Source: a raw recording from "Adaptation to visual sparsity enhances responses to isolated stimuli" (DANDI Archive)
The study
The authors image genetically targeted neurons of the motion-vision pathways in the optic lobe of living, head-fixed female Drosophila (2-7 days old) viewing light and dark patterns. They ask whether and how these neurons adapt to stimulus sparsity, that is, whether contrast changes are rare and isolated or dense.

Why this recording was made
It is one of many across several cell types and was not chosen for what it shows. Tm3 neurons, medulla cells assigned to the ON (brightening) pathway, express GCaMP6f (brighter = more calcium). Top: fluorescence, fixed contrast, gamma 0.8. Bottom: difference from each pixel's clip median (grey none, white brighter, black dimmer). One optical plane; first minute (0-59.69 s) of a 15 min recording; 195 frames, each averaging 4 raw frames, about 0.31 s apart at the stated 13 frames/s (the file also carries a conflicting rate of 3). Stimulus identity and times are not recorded; scale unknown; orientation may be rotated or mirrored. Background was subtracted per frame and the images smoothed, so brief or fine signals may be blurred. Speckle is photon noise; paired black and white edges may be tissue motion; faint stripes may be stray stimulus light. Bleaching was not corrected.

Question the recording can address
Does Tm3 calcium fluorescence change during this minute, and if so where, when and in which direction?

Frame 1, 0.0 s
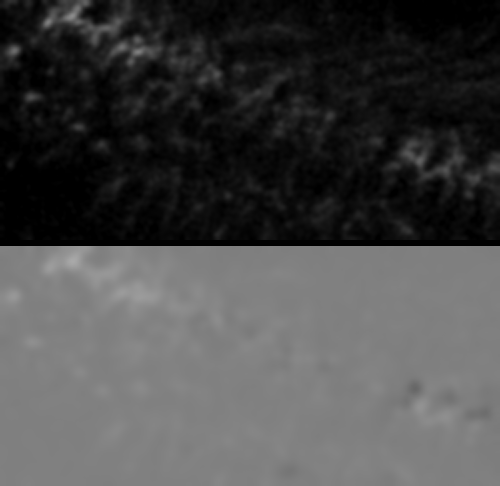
Tm3 neurons carry brightening signals from the outer medulla to its deeper layers and on to the lobula. Each columnar cell has its cell body in the medulla cortex and sends a slender neurite through the neuropil, branching in particular layers. In other work, photoreceptors drive L1, whose glutamate inhibits Tm3; brightening quiets L1 and so releases Tm3, which then excites T4 direction-selective dendrites with acetylcholine. Depolarisation opens calcium channels, and GCaMP6f reports the calcium that enters. The experiment asks whether this response is rescaled when contrast changes are rare or dense.

Here the Tm3 arbors already differ in brightness: knotted clusters at the two ends of a band are joined by dimmer processes, with fine fibres and isolated puncta alongside. The clusters are probably layered branches or terminals, but this plane does not identify the layer. One cluster and its neighbouring puncta sit above their clip median, consistent with higher calcium at the start, perhaps a response to scan or display onset, though bleaching or a focus shift could produce the same. The far cluster pairs brighter and dimmer edges, which suggests displaced tissue rather than calcium. Resting brightness also reflects GCaMP expression, so one frame cannot show a stimulus response.

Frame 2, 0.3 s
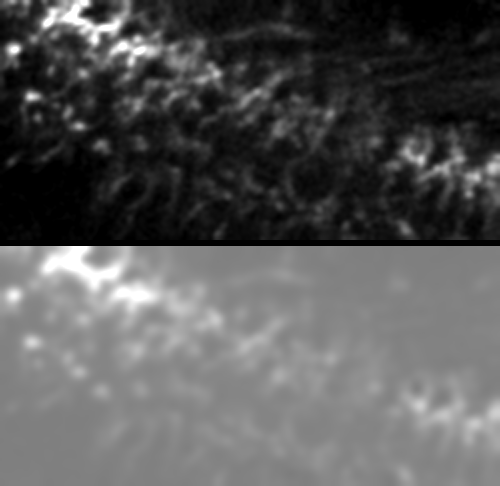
The Tm3 arbors brighten together within one 0.3 s step: both end clusters, the processes between them, the isolated puncta and even the faint fibres. The gain is unequal, about 3.5-fold in the brightest cluster and puncta, 2.3-fold in the far cluster's knob and 1.7-fold in the fibres. GCaMP6f can rise this fast, so shared calcium entry is plausible: a sudden brightening, perhaps the display or the scanning laser itself reaching the photoreceptors, would quiet L1 and release many Tm3 cells at once. Nothing here identifies such a trigger.

The alternative is instrumental. If the shutter or laser power was still coming up during the first averaged frame, all structures should gain by much the same factor, so startup could supply only part of the rise in the clusters. A focus change also fits poorly, because the branch pattern of both clusters is kept. The 0.0 s frame remains an unsafe baseline, but a calcium rise at the start has become more likely. The far cluster is now mostly positive, so displacement alone no longer accounts for it.

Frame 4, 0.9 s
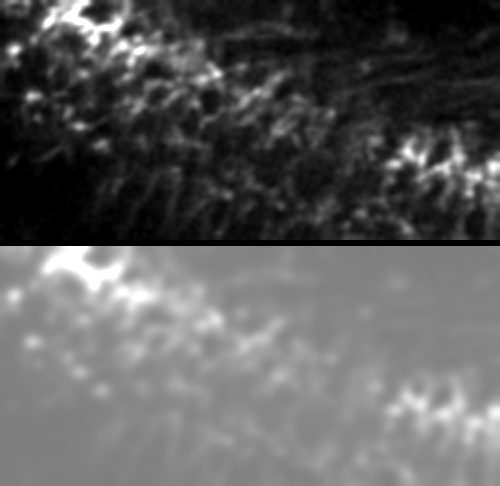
The Tm3 arbors stay elevated for another 0.6 s, and most are still gaining, which suggests that calcium is still building or that GCaMP6f is still catching up. The far cluster strengthens most: its knob rises by almost half and its branching arm by about half, while the middle of the band gains about a fifth, the fibres beside the band about an eighth and the puncta only slightly. The brightest cluster appears to hold its level, though its thickest branches exceed the display range, so its true course is hidden.

The branches largely keep their pattern as they brighten, and the ring of fine processes around a rounded dark profile below the band, perhaps an unlabelled cell body, trachea or glial-wrapped space, is still there. That continuity favours in-place calcium entry over a change of depth, although a small focus shift cannot be excluded. The slower rise at the far end could mean that those cells were released from L1 inhibition later or less abruptly. No shared decay like that after a brief transient has begun, so sustained Tm3 depolarisation is the simpler reading of the early elevation.

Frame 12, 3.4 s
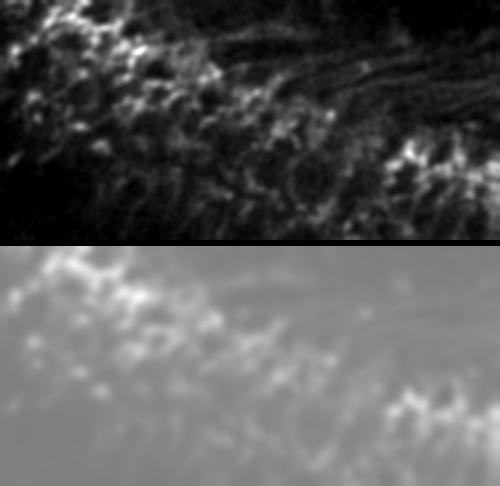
The brightest Tm3 cluster loses much of its signal, and it does so late: it holds a high level until about 2.5 s, then falls by about a third over the three steps to 3.4 s. The far cluster and the middle of the band lose only about a tenth to a sixth over the same time, so the drop is mainly local and is too fast and too uneven for simple bleaching.

Calcium clearance from this cluster's branches could produce such a fall, as Tm3 input weakens and channels close. The whole field also jumps at 2.5-2.8 s and returns by 3.1 s, with slight changes in how sharply fine processes and the ring around the rounded dark profile are drawn, so depth probably changes a little too. The cluster, however, keeps dimming through the jump and after the return, and its branches keep their pattern. A local calcium decline is therefore the better explanation, with focus a smaller contributor. All arbors remain well above their clip median, so this is a partial fall from the early elevation, not its end.

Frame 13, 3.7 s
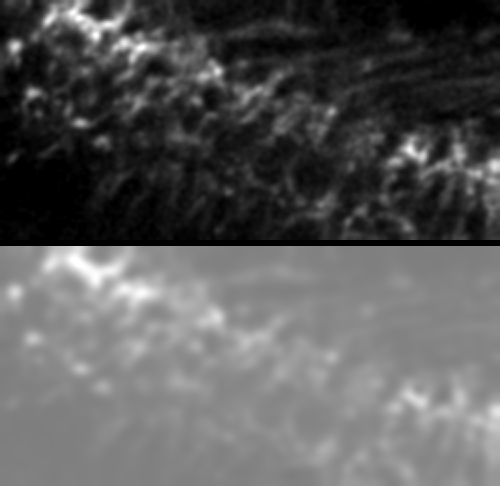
The Tm3 arbors are displaced together in this step, and movement explains most of what changes. Both end clusters, the puncta and the fibres beside the band shift by nearly the same small distance in the same direction, so the tissue moves almost as a block through the field with little tilt or deformation. Muscle or gut contractions could probably move the brain like this; the cause is not visible.

Their fluorescence changes little. The first cluster regains about a tenth of its signal, while the puncta and the middle of the band lose about 5-7%. The fine lower branches of the far cluster lose about a quarter and details below the band are drawn somewhat differently, so the plane may also sit at a slightly different depth, but the ring around the rounded dark profile persists and both clusters keep their branching shape. The mixture of small gains and losses offers no evidence for a new shared Tm3 response. The early elevation simply continues, and the partial recovery of the first cluster is too small to assign to calcium.

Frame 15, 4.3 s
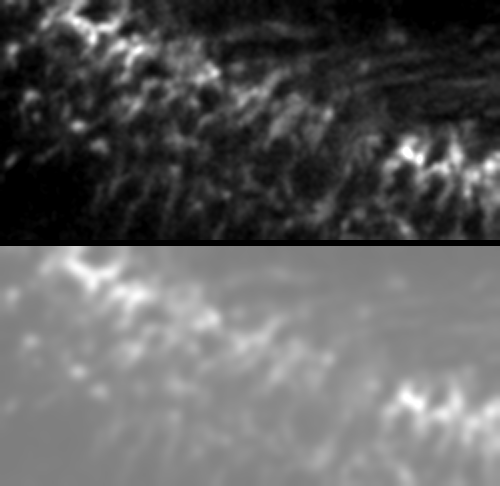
The Tm3 arbors of the far cluster are now the strongest gainers: the knob nearest the middle of the band rises by about two-fifths and its neighbouring arm by half over 0.6 s, while their branching shape is kept. In-place brightening is what calcium entry into a few Tm3 cells would produce, so a local response is plausible here.

The gain is not confined to that cluster. The middle of the band and the fine processes below it brighten by about a third and the fibres by about a fifth, whereas the first cluster and its puncta hold roughly steady or dim a little. A drop in inhibition strongest at the far end would give this gradient, and a uniform laser change would not.

Both ends of the band and the fibres also shift sideways by nearly the same distance, so the tissue is still moving as a block. Some refocusing may add to the gain, but the far cluster looks much as it did in its early bright phase and the ring around the dark profile remains, so a calcium increase on top of motion fits best.

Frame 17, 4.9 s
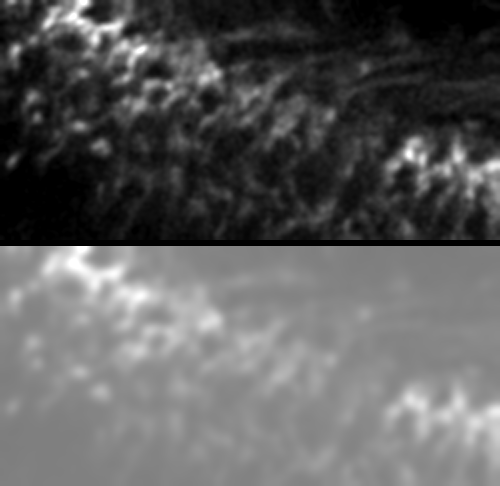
The Tm3 arbors at the two ends of the band now change in opposite directions. In the far cluster, the knob that had just brightened loses about a fifth over two steps and separates into smaller lobes, and its arm and the middle of the band also weaken. Around the first cluster, the upper branches and the neighbouring puncta gain about a sixth, mostly in the second step, and small dark profiles there stay ringed by branches, probably Tm3 processes passing around unlabelled neurites or glia.

The knob's fall is compatible with GCaMP6f decay after a brief local calcium rise, but the far cluster's pattern also changes, and below it the ring around the rounded dark profile gives way to an oblique strand as loops fade. Those exchanges imply a small step in depth, so the far cluster's loss cannot be assigned to calcium alone. The first cluster's gain could be calcium returning after its earlier partial fall, though the same depth step may have favoured it. No rise or fall is shared by all the arbors.

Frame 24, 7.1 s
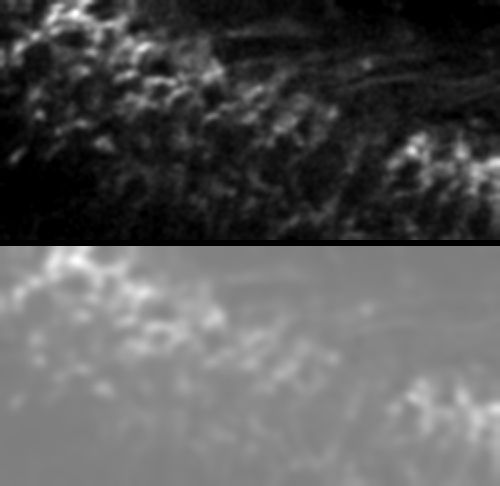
The Tm3 arbors drift down only slowly for about 2 s. The far cluster keeps its shape and loses about an eighth of its knob signal by 6.8 s, the middle of the band and the fibres lose a similar fraction, and the first cluster rises slightly to 5.8 s before falling by about a fifth. A gentle loss shared by separate arbors could be calcium settling from an elevated start or GCaMP bleaching; slow defocus could contribute. No Tm3 arbor shows an abrupt rise with stable outlines, so a discrete brightening response is not evident here.

The last step, to 7.1 s, steepens the loss. Both clusters, the middle of the band, the puncta and the processes below it all dim by about 5-15%, the fibres only slightly. The tissue shifts sideways as a block at the same moment and the far cluster's fine lower branches are drawn less clearly, so motion may add to the loss. Yet the first cluster's branches keep their pattern, which makes the beginning of a shared fall in Tm3 calcium at least as likely.

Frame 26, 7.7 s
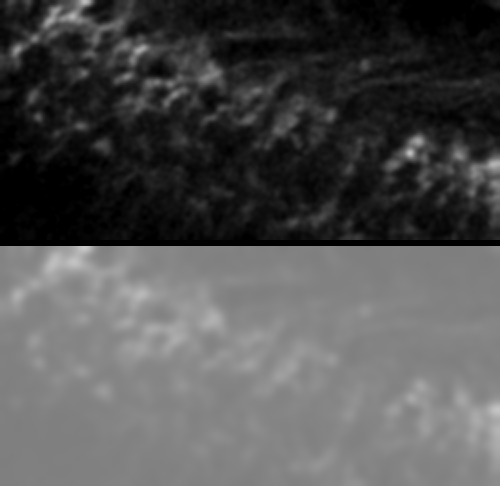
The Tm3 arbors now dim steeply together, and this is the best candidate so far for a shared fall in calcium. Over two successive 0.3 s steps the first cluster loses almost two-fifths of its signal, the puncta about a third, and the middle of the band and the far knob about a quarter, while their branches stay recognisable, including those around the dark gaps of the first cluster. A darkening in view could do this, since L1 would release more glutamate and inhibit Tm3, and GCaMP6f can decay this quickly; no stimulus record confirms it.

The fibres beside the band lose only about a sixth, so a simple drop in laser power fits poorly, and bleaching would not suddenly accelerate after seconds of near-constant signal. The tissue shifts back toward its earlier position during the fall, and the far cluster's fine lower branches become indistinct, partly because they are now dim, so some refocusing may be mixed in. The arbors stay above their clip median: they are leaving the early elevation but have not yet reached their usual level.

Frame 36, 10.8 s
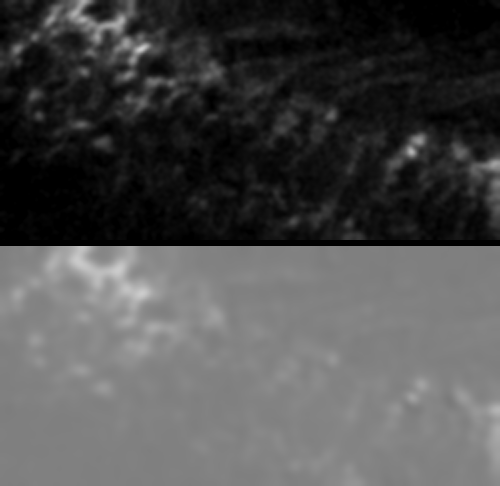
The Tm3 arbors give a clear candidate for a brief shared calcium rise, after a smaller one. The fall bottoms near 8.3 s, with the first cluster still about 2.5 times its clip median. That cluster and its puncta then rise modestly at 8.9 s, dip at 9.2 s, and by 9.8 s climb with the middle of the band, the first cluster to about five times its median. They weaken from 10.2 s and more by 10.8 s. The puncta and the branches around dark gaps brighten in place, as expected if several Tm3 cells were released from L1 inhibition and calcium then cleared. A luminance change could do this, but none is recorded.

The far cluster's knob gains little, arguing against a simple rise in laser power; its cells may view a different part of the display. The first cluster's upper branches, which ring a dark profile throughout, keep their pattern as they dim, so its fall fits calcium clearance. The whole field shifts at 10.5 s and the far cluster's outline alters by 10.8 s, so motion or a depth change does affect that end. The dimming at 7.7 s was therefore followed by a fluctuation, not a one-way settling.

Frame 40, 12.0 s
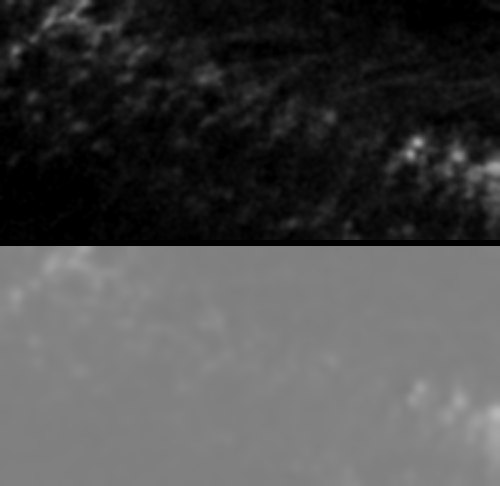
The Tm3 arbors of the formerly brightest cluster lose about two-thirds of their remaining elevation, ending at nearly twice their clip median and brightest along the outer upper branches. The steepest loss falls between 10.8 and 11.4 s and takes the puncta and the middle of the band with it, largely in place, as calcium clearance after the brief rise near 9.8 s would do. The puncta recover slightly at 11.7 s before dimming again, so the decline is uneven.

The far cluster goes the other way in part: the arm beside its knob falls until 11.1 s, then gains about two-fifths by 12.0 s and forms a bright lobe, while the knob itself barely changes. Both ends shift by nearly the same amount over these steps, so tilting tissue is not needed. A few Tm3 cells at that end could be gaining calcium as others lose it, which would suit cells viewing different parts of the display. A small change in depth could also bring the lobe into view, so this rise is less secure than the decline in the first cluster.

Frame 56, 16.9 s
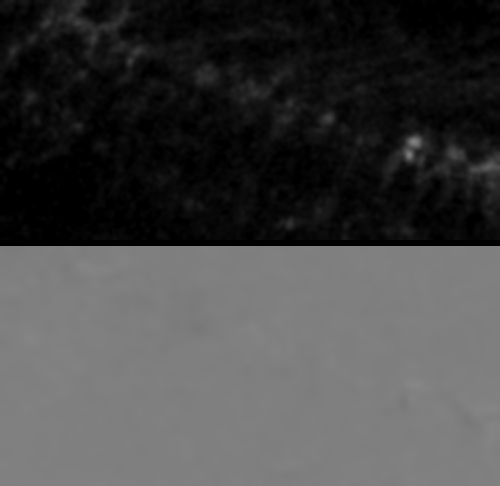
The Tm3 arbors settle to their typical level for this minute: by 16.9 s both end clusters lie close to the clip median, but they take different routes. The first cluster dims at 12.9 s, recovers along its upper branches to about twice its median by 14.5 s, then falls sharply by 15.4 s. The far cluster is strong at 12.9 s, weakens through 13.5-15.4 s, rebounds slightly at 15.7-16.0 s together with the middle of the band, and drops again. The decline I read as calcium clearance at 12.0 s was therefore not final.

The far knob's paired lobes and the first cluster's upper branches stay recognisable as they dim, so falling calcium there is plausible. The out-of-step changes could reflect cells viewing different parts of the display; slight changes of depth may add to them, and by 16.9 s the finer branches are too dim to judge.

Bleaching may contribute to the overall loss, but it cannot explain the recoveries or the abrupt falls. No sustained, shared Tm3 rise appears, and the trigger for the elevated start remains unknown.

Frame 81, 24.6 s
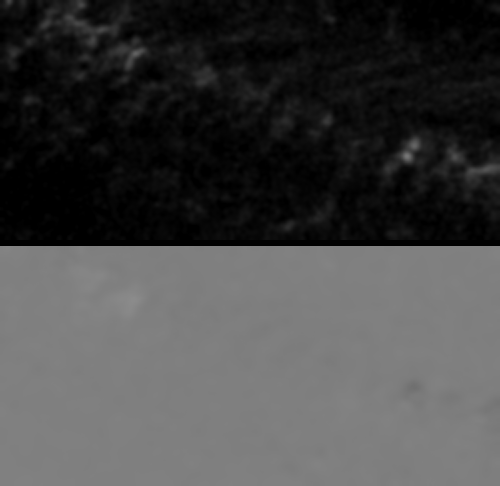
The Tm3 arbors brighten in successive places from a calmer baseline, and the far cluster then gives the strongest rise of the interval. The first cluster's band-facing branch brightens first, from 17.2 s, the middle of the band peaks at 18.2 s, and the cluster's upper branches reach about twice their median at 18.5-19.1 s; the far cluster's outermost branches rise too, while its knob gains little. Most of this is gone by 19.4 s. At 20.3 s the far arm and outermost branches more than double, largely within one step, and the knob rises by over a third; they are back near baseline by 21 s as the first cluster changes little. The branches that light up are those bright in the early phase, so calcium entering and clearing is a better reading than refocusing, and a laser change would not spare one end.

At 23.7-24.0 s the band-facing branch and the middle of the band brighten together by about half; by 24.6 s only the branch is still raised. Release from L1 inhibition in different cells at different times would do this, though no stimulus is recorded. With the baseline now near the median, the high start looks like a separate early phase.

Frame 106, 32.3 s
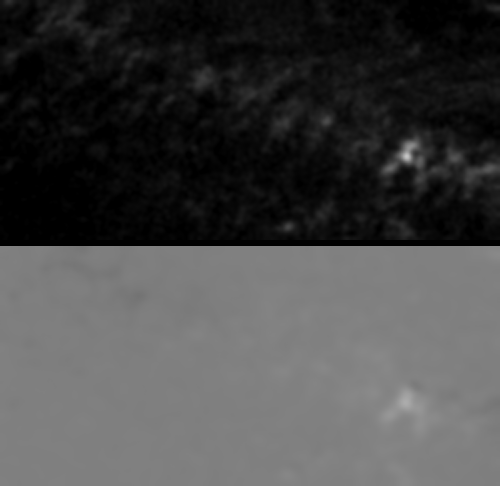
The Tm3 arbors brighten locally and in order, as expected if neighbouring cells view different points in space and are released from L1 inhibition in turn. At 25.8 s the middle of the band rises by about 70%; at 26.2 s the patch nearer the first cluster peaks; at 26.5 s the first cluster's band-facing branch nearly doubles for one frame. The brightening thus travels toward the first cluster in about 0.6 s. Small repeats follow in the branch at 27.7 s and mid-band at 28.0 s.

After a quieter spell near the median, the middle of the band gains slightly at 32.0 s, and one step later, at 32.3 s, the far knob, the processes between it and the band, and the branches below it rise by about 70-110%, while the neighbouring arm barely changes and the first cluster sits below its median. The direction is now toward the far end.

Calcium entry is convincing here, because a block movement of the tissue would not light separate places in sequence. The far knob's two lobes partly merge as it brightens, which could be refocusing, but the same branches were bright in the early phase, so active processes between the lobes could also fill the gap. An ordered sequence suggests a pattern moving across view, though no stimulus record can confirm it.

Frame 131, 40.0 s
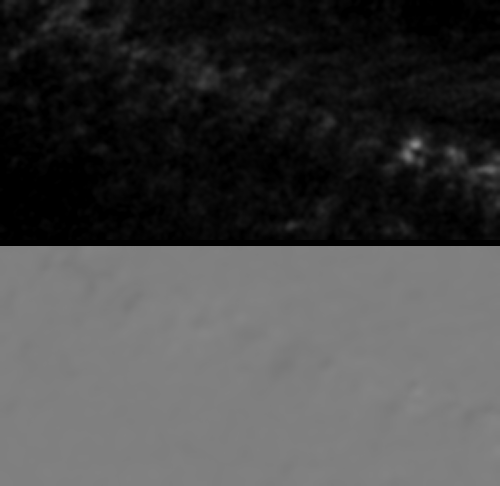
The Tm3 arbors at the two ends of the band brighten at different times. The far knob's bright phase fades within about 1 s, fast enough for calcium clearance, and at 33.2 s the first cluster's band-facing branch rises almost to twice its median, with its upper branches and the middle of the band up by about half. A weaker rise of the first cluster and mid-band follows at 36.3-36.6 s, with the far cluster slightly down. By 37.2-37.5 s the far cluster's outermost branches and then its knob brighten, while the first cluster dips about a third below its median. A last, smaller rise at 39.1-39.4 s takes in the far cluster and then the first cluster's upper branches, and by 40.0 s most arbors are back near their median.

Cells viewing different parts of a changing display could alternate like this as L1 inhibition lifts in one place and returns in another. Motion is a partial rival at 37.2-37.5 s, when the two ends shift slightly differently and the outer branches split into strands. It is a weaker rival for the rise at 33.2 s, where the first cluster brightens in place. No sustained Tm3 change has developed.

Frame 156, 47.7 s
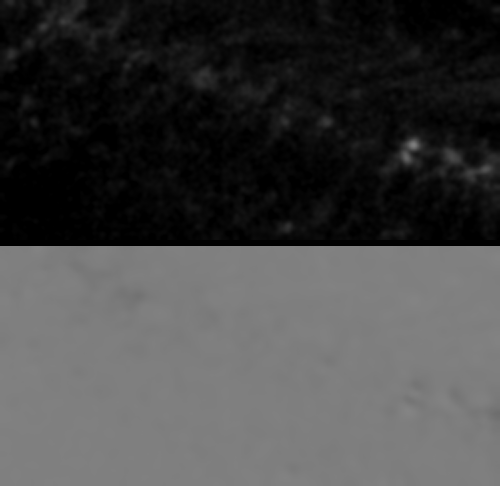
The Tm3 arbors carry a brief brightening along the band, end to end, and this ordered sequence is strong evidence for calcium. From 43.4 s the first cluster's band-facing and upper branches rise; the patch beside them doubles by 44.0-44.3 s; the middle of the band peaks at 44.6 s at two to three times its baseline; and at 44.6 s the far knob and the processes leading to it also nearly double. By then the first cluster is back at its median, and the whole band follows by about 45.2 s. The far end thus lights as the near end fades, as expected if L1 inhibition lifts from neighbouring Tm3 cells in turn, for example as a bright edge crosses their view; that trigger is a guess.

A second rise at 45.8 s doubles the first cluster's band-facing branch and raises the middle of the band by about 70%. By 46.2 s the mid-band has largely fallen while the first cluster stays high, and it is back near baseline by 46.8 s. The far cluster hardly joins, so its dim and bright edges then reflect motion.

The branches light in place, and the clusters and fibres shift together by only a small distance, so motion cannot produce the sequence. A laser change would brighten all groups at once.

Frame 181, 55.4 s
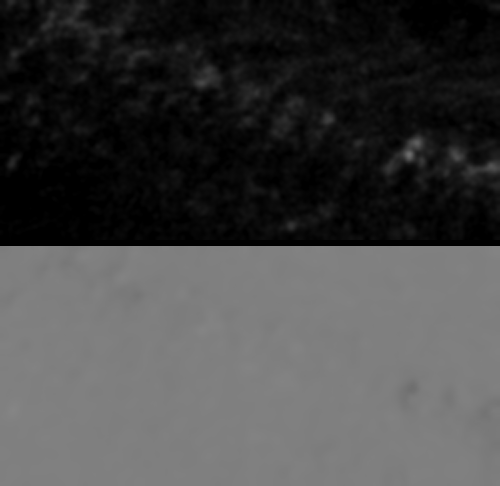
The Tm3 arbors brighten twice, each time in order toward the first cluster, which again fits calcium entering different cells in turn. At 49.8 s the far knob and its outermost branches rise by about half, and the processes between the knob and the band reach about 2.5 times their baseline; at 50.2 s the middle of the band nearly doubles; at 50.5 s the first cluster gains about a third. By 51.7 s nearly all of it is gone, apart from a short return of the outermost branches at 50.8 s. The direction is opposite to the sequence at 43.7-44.6 s, as a pattern moving the other way, or separate flashes, could cause.

A weaker rise at 52.6-53.2 s takes in the far outer branches and then the first cluster. At 53.8 s the middle of the band and the first cluster's cup of branches around a dark profile brighten together by about 70-80%; at 54.2 s the cup peaks at twice its baseline as the mid-band fades, and by 55.4 s it is back near its median. The cup was visible beforehand and the far knob's lobes barely change, so release from L1 inhibition followed by calcium clearance fits better than motion. Some motion accompanies the weak rise at 52.9 s, when the two ends shift differently.

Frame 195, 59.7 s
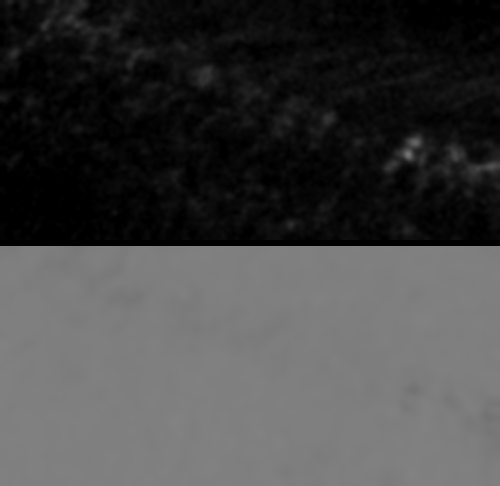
The Tm3 arbors give one last brief calcium candidate, then all groups settle below their clip median. At 56.3 s the mid-band patch nearest the first cluster rises by about two-thirds; one step later the processes before the far knob double, the knob and its lower branches rise by about 70-80%, and the neighbouring arm by nearly half. By 57.2 s the rise is over. The first cluster stays slightly dim throughout, so a laser change fits poorly. The branches that brighten match those bright in the early phase, and the order along the band repeats that of 43.7-44.6 s, so local lifting of L1 inhibition followed by calcium clearance is the better reading, although a dim edge beside the brighter lobe shows that the tissue also moves a little.

By the end most groups lie about a quarter to a third below their median, which could be lower resting calcium or bleaching. Over the minute, Tm3 fluorescence falls from a high early phase, probably raised calcium of unknown trigger, then shows brief rises that mostly last about 1 s and often pass along the band in either direction. Those ordered sequences are the best evidence for calcium responses; without stimulus times, none can be tied to brightening or sparsity.

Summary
Tm3 neurons carry brightening signals through the medulla. In other work, brightening quiets L1, its glutamatergic inhibition of Tm3 lifts, and calcium enters the depolarised Tm3 arbors, raising GCaMP6f fluorescence (PMC6845231). Here all arbors brighten between 0.0 and 0.3 s and most keep gaining for another second. The first cluster reaches nearly eight times its clip median and the far knob about three and a half times. The unequal gains and stable branch pattern favour raised calcium, with imaging startup contributing at most part. The tissue moves nearly as a block, with a small depth step at 4.6-4.9 s. A steep shared fall (7.1-8.3 s) is followed by a shared rise near 9.8 s, and both clusters reach their usual level by 16.9 s.

Later rises mostly last about 1 s and are often ordered. Brightening passes from the first cluster through the mid-band to the far knob at 43.7-44.6 s, and the opposite way at 49.8-50.5 s; shorter sequences occur at 25.8-26.5, 32.0-32.3, 53.8-54.2 and 56.3-56.6 s. The far cluster's arm and outer branches more than double at 20.3 s. Neighbouring cells viewing a changing pattern could respond this way. All groups end below their median.

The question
Yes, Tm3 fluorescence clearly changes. It is high everywhere for the first 7 s, falls in steps to its usual level by 16.9 s, and then rises briefly in particular places: the first cluster at 18.5, 33.2, 45.8 and 54.2 s, the mid-band at 25.8, 44.6, 50.2 and 53.8 s, and the far cluster at 20.3, 32.3, 44.6, 49.8 and 56.6 s. Most rises are 1.5- to 3-fold, far larger than the measured sideways motion could produce, and they light different groups in turn, so motion, bleaching or a laser change does not explain them; a brief depth change could still alter individual sizes. The early level is less secure as a calcium measure, because startup, slow depth drift and bleaching may contribute. Without stimulus times, no change can be assigned to brightening, darkening or sparsity.

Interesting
1. Brightening passes along the band in both directions within about 0.3-0.9 s. If neighbouring Tm3 arbors sample neighbouring points in space, a moving edge or a series of local flashes would do this; activity spreading without a stimulus is also possible. I am confident of the order in the two longest sequences, not of the cause. Mapping receptive fields with local flashes, and recording in darkness with a calcium-insensitive second fluorophore, would test it.

2. The first cluster and its puncta lose far more of their early signal than the far knob, which is the brightest structure at rest later on. This could be a regional response to light or laser onset that adapts, but depth drift or uneven bleaching is possible. The first minute of a Tm1 (OFF-pathway) recording from another fly starts bright and falls to its usual level within about 1 s, so a dim first frame followed by a high plateau is not a general startup effect. Repeated laser onsets with volumetric imaging and a control fluorophore would test it.

3. When the far cluster brightens later, the gain follows the branches that were bright in the early phase more closely than its resting pattern. Active Tm3 processes may thus differ from those that dominate at rest, where GCaMP expression may matter more. A repeated return to the early depth is the alternative. A second, calcium-insensitive label would separate the two.

